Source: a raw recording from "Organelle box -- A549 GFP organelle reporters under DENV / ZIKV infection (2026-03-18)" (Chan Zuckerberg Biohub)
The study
Live A549 human lung adenocarcinoma cells, each well carrying one GFP-tagged organelle marker, were imaged in 3D every 6 h on a spinning-disk confocal in four conditions: two uninfected replicate wells, one Dengue-infected and one Zika-infected.

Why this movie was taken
It is one of 16 uninfected control fields (wells A2 and B2) for the TOMM70 marker, and comes from well B2; 8 Dengue and 9 Zika fields share its layout, scale, frame spacing and fixed contrast. It was not chosen for what it shows. Left panel: GFP-TOMM70 (mitochondrial outer membrane), a maximum projection that may not span the cells' whole depth, reduced in size, gamma 0.7; the brightest parts can saturate. Right panel: label-free phase of the same field, one plane, reconstructed from brightfield. Scale 0.353 µm per pixel. Only 4 frames, at 0, 6, 12 and 18 h after the first, so cells can move, divide or detach unseen between frames. No virus was added to this well. Bleaching, drift and focus were not corrected. Fields of one well may overlap and are not independent replicates.

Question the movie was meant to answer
What do the mitochondrial marker's distribution and brightness, and the cells' shape and number, look like over 18 h without infection, as a baseline for the infected wells?

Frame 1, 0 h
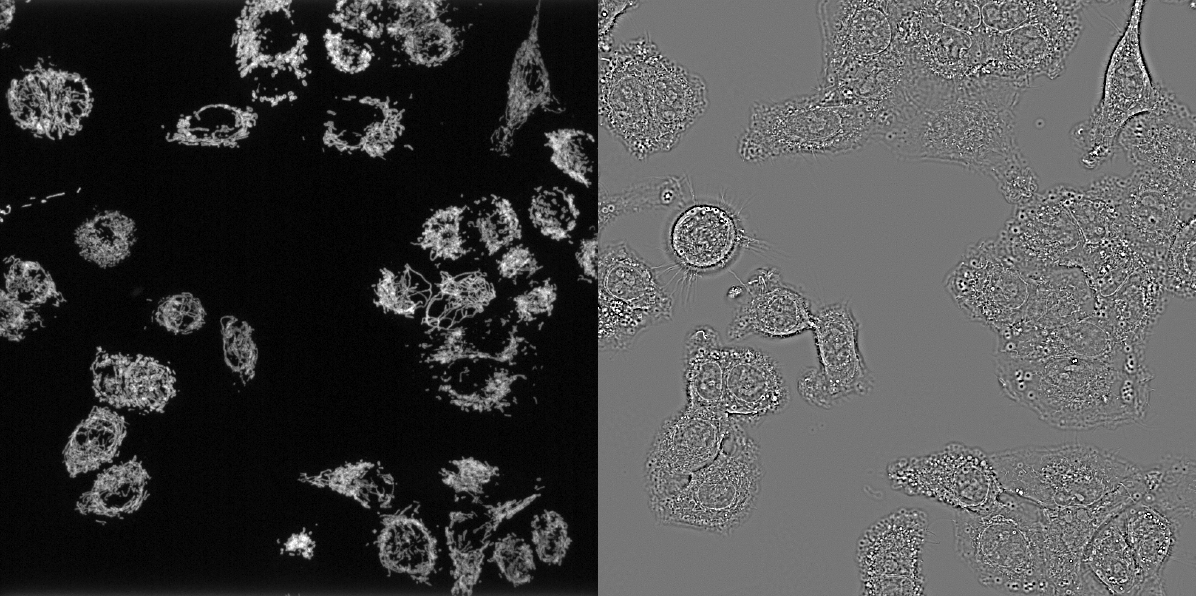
These A549 lung epithelial cells carry GFP on TOMM70, an outer-membrane receptor that receives precursor proteins from Hsp70/Hsp90 for import into mitochondria. Other work also links TOMM70 to MAVS antiviral signalling, and flaviviruses are known to remodel mitochondria. This uninfected well shows how much the organelle varies without virus, through fusion, fission, transport along microtubules and the cell cycle.

At 0 h most cells are flat and attached, in epithelial islands with open substrate between them. Their mitochondria are mostly tubules gathered around a dark nucleus, leaving the thin cell margins sparsely filled. A few lie end to end along a slender process at the edge of the field, as expected if microtubules guide them there. Network form already differs: some cells in the large island have long, looping tubules, while cells near the top have short pieces, some with hollow-looking profiles because the label outlines the outer membrane. Fragmentation alone therefore cannot identify infection.

One cell has rounded up, held by radiating retraction fibres, with short mitochondria dispersed around a central clearing. It is probably in mitosis, when fission normally prepares mitochondria for partitioning, though early detachment is possible; the chromosomes are not labelled.

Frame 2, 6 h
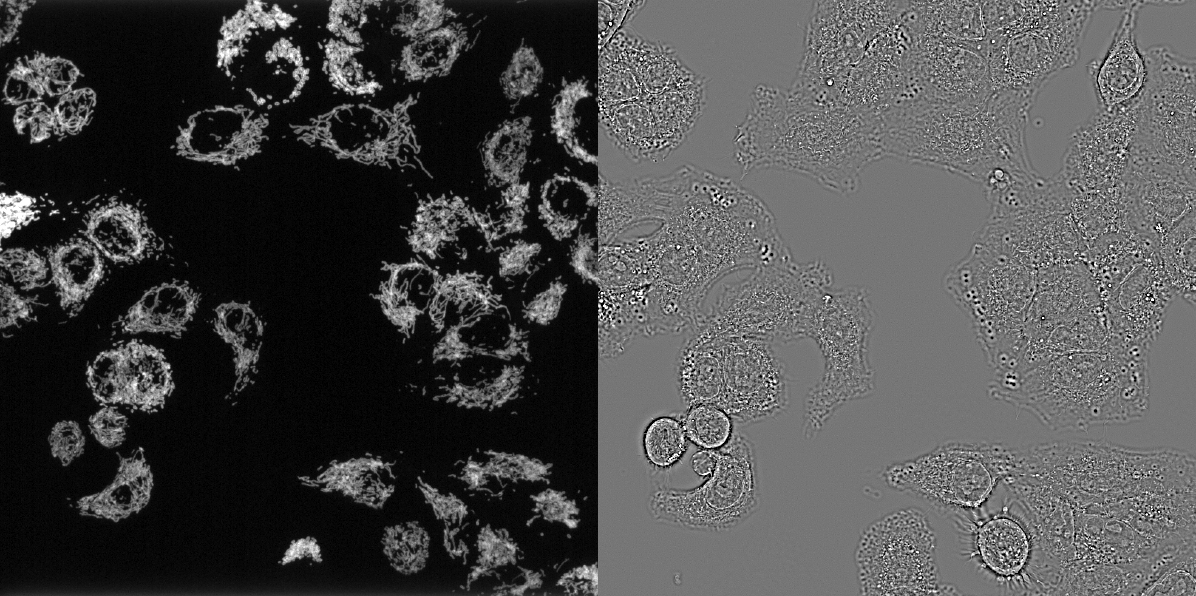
The population is proliferating, and its mitochondria are being rebuilt along with cell shape. Where the rounded cell stood at 0 h, two flattened neighbours now carry mitochondrial rings around their nuclei. They are probably its daughters, which favours mitosis over detachment, although the division itself fell between frames. Their mitochondria are still about as short as the rounded cell's, so respreading has not yet restored long tubules. In the small separate island above, two adjoining cells have become four, so both probably divided and reattached within 6 h. Lower down, one of two flat cells has apparently given way to a pair of small round cells with compact mitochondria, probably just divided; the other curves around the space it left. In the lower island, a previously flat cell has rounded on retraction fibres with dispersed, short mitochondria, as expected on entering mitosis.

Outside division, a flat cell near the top has stretched its network into branching tubules over a wider area. Its free ends per length hardly change, so spreading and untangling explain this at least as well as fusion. Its upper neighbour still has short, hollow-looking mitochondria, so that form can persist without virus. A far brighter cell has entered at the left edge, probably the owner of the slender process seen there at 0 h; higher GFP-TOMM70 expression is likelier than a field-wide response.

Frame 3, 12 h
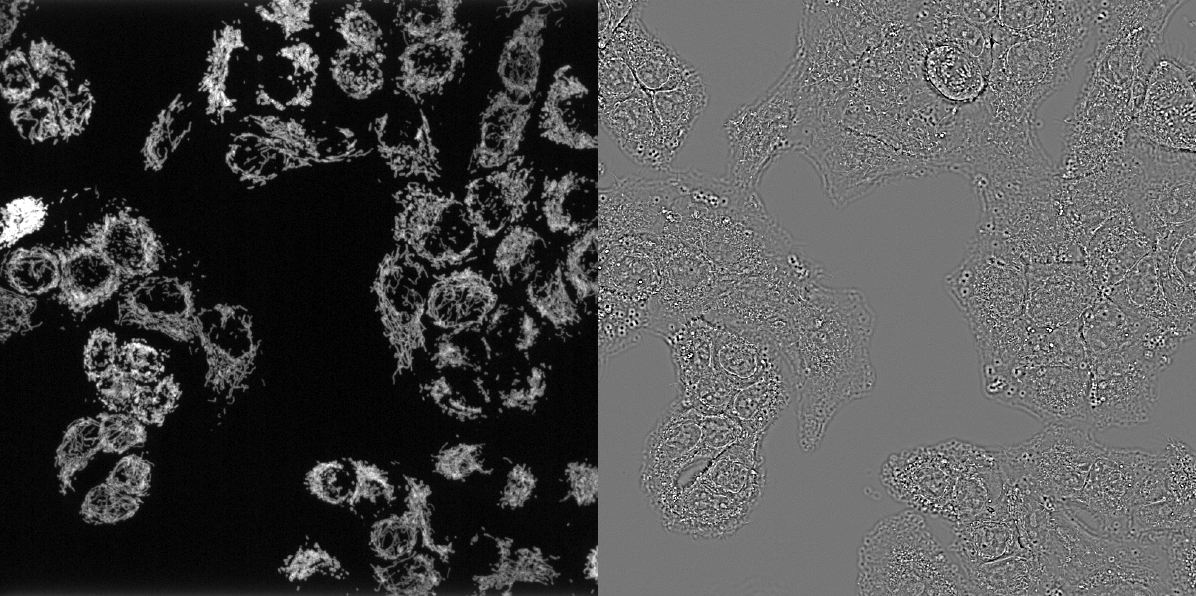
Division has now reached most of the islands, and daughters are respreading while they rebuild their networks. The small round pair has flattened into cells with perinuclear tubules, and the curved cell beside it has itself become two. Just above, two adjoining cells with short mitochondria have become four, and all four keep that short form, so it can pass through division. At the lower margin of the right-hand island two wide cells are now four. In the lower island, the rounded cell on retraction fibres is gone and small flat cells occupy its place, probably its daughters, while a tapered neighbour has also become two. No cytokinesis was seen. Adjoining cells doubling in the same interval would fit sisters sharing cycle timing, as found in other cell types (PMC7018508), though their kinship is a guess. A cell in the top island has now rounded up with short, dispersed mitochondria, probably entering mitosis.

Cells that stay flat remodel too. A narrow cell at the gap-facing margin of the left island has broadened against its neighbour, and its tubules fan into the wider cytoplasm, probably along a rearranged microtubule array. The upper and left islands now meet through spreading margins, while the central gap persists.

Near the top, short, thick mitochondria remain close to cells with long tubules. The very bright left-edge cell stays bright without its neighbours brightening, consistent with cell-specific GFP-TOMM70 expression.

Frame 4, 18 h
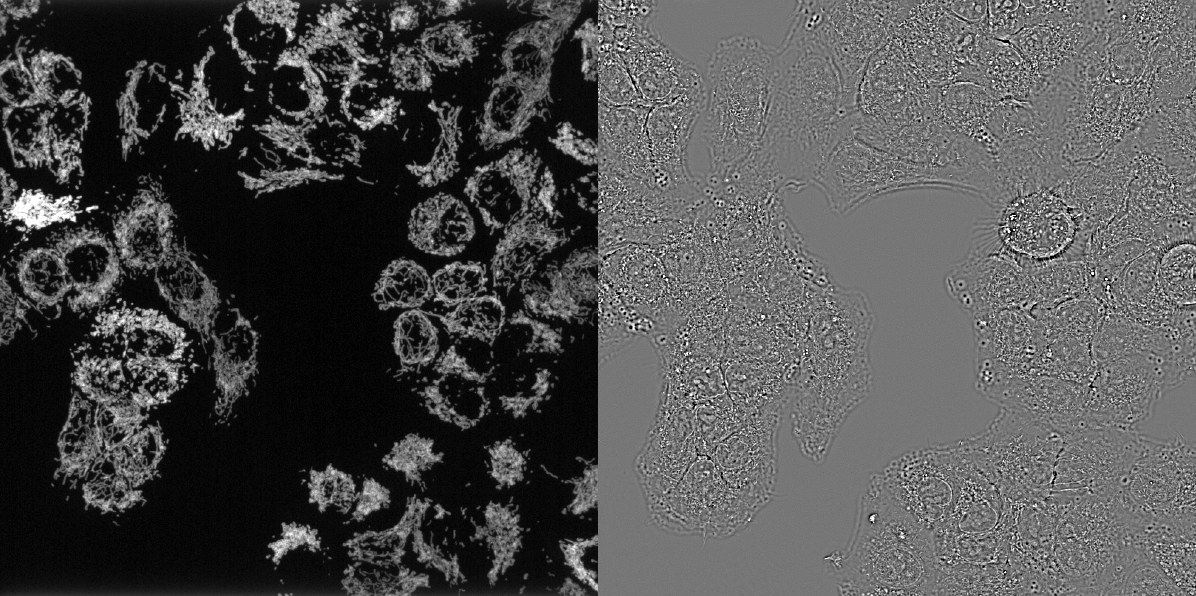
The uninfected population is still dividing and closing up; cells now cover about three quarters of the field, up from roughly half at 0 h. The rounded cell in the top island is gone and flat cells fill its place, consistent with a completed division. At the inner margin of the right-hand island, a new cell has rounded on retraction fibres, probably entering mitosis; its dispersed mitochondria are less broken up than those of the cell rounded at 0 h, so fission may be incomplete. Another is rounding at the field edge. Just below the first, four small cells with perinuclear tubules occupy ground held by about two larger cells, probably daughters of unseen divisions.

The compact lower-left island has spread and closed most of the space between it and the island above. Its four upper cells still hold the short, scattered mitochondria that this group has carried since 0 h, now over a wider area, while the cells below keep longer tubules. A balance tilted toward fission can therefore persist through division and spreading without virus. The cell at the gap-facing margin also keeps its tubules.

Along the central gap, the upper island keeps a smooth concave edge, perhaps under actomyosin tension, and a bundle of mitochondria now lies parallel to it. The very bright cell has spread inward and remains an outlier. No field-wide collapse or brightening of the marker has developed by 18 h.

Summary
A549 cells grow as spreading epithelial islands and rebuild their mitochondria as they divide, flatten and move. TOMM70 marks the outer membrane, so its pattern reflects fission, fusion and transport, but not respiration or membrane potential. At 0 h most cells were flat with perinuclear tubules, while one cell had rounded on retraction fibres with dispersed, short mitochondria. By 6 h two flat, probable daughters stood in its place, two cells in a separate island had become four, a small round pair had appeared lower down and another cell had rounded. By 12 h these sites held flat cells, and cells had doubled in several more places, including a pair with short mitochondria that became four without losing that form. A cell in the top island had rounded. By 18 h it was replaced by flat cells, two larger cells at the right had apparently become four, and two others there were round or rounding. The islands on the left merged, though the central gap stayed open. Network form differed cell by cell, without field-wide change. Every division is inferred, because none was caught between frames.

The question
The movie answers this partly. Without virus, TOMM70 is mainly perinuclear and tubular, but short pieces occur in flat cells near the top (0–12 h) and in one group in the lower-left island (all frames). Short mitochondria alone therefore cannot reveal the mitofusin loss reported in Dengue-infected A549 cells (PMC4696832). Mean brightness of labelled mitochondria falls slightly, by about 6% over 18 h, and by 8–9% in two other uninfected fields; bleaching could cause this. One outlier is more than twice as bright from 6 to 18 h, with about a third of its signal saturated. Cells are mostly flat, with one to three round or rounding in each frame. About a dozen cells followed by position appear to have doubled, and covered area rises from about 54% to 75%, by division, spreading and some entry. It also rises in both other control fields. Four frames cannot give division or fusion rates, and three fields do not set the normal range.

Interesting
1. Short mitochondria cluster among neighbours and persist: two adjoining cells at 0 and 6 h, four at 12 and 18 h, all with more broken mitochondria than the tubular cells touching them (about 43 against 34 free ends per 100 µm of network at 18 h). Sister cells may inherit a fission–fusion state, or share local stress. Because the difference outlasts a division, a passing cell-cycle stage is less likely. Confidence is moderate for the pattern, low for the cause and kinship. Lineage tracking every 10 minutes with a cell-cycle reporter, plus DRP1 inhibition, would test this.

2. A flat cell at the lower edge keeps its mitochondria in a compact cap beside the nucleus, covering far less than its visible footprint in all four frames, although the cap widens from about 90 to 150–180 µm² as the cell spreads. Retraction toward the microtubule-organising centre could do this, and it might be mistaken for an infection effect; another uninfected field holds similar compact clumps. Confidence is moderate; the cell is cut by the field edge, and mitochondria outside the projected depth could be missing. Full-depth stacks with tubulin and membrane-potential dyes would help.

3. At 18 h mitochondria align along the upper island's smooth, concave edge. The edge was already concave earlier, but the parallel bundle is clear only in this frame. Tension may organise actin and microtubules there. Confidence is low; laser cutting of the edge, or myosin inhibition with actin imaging, would test it.

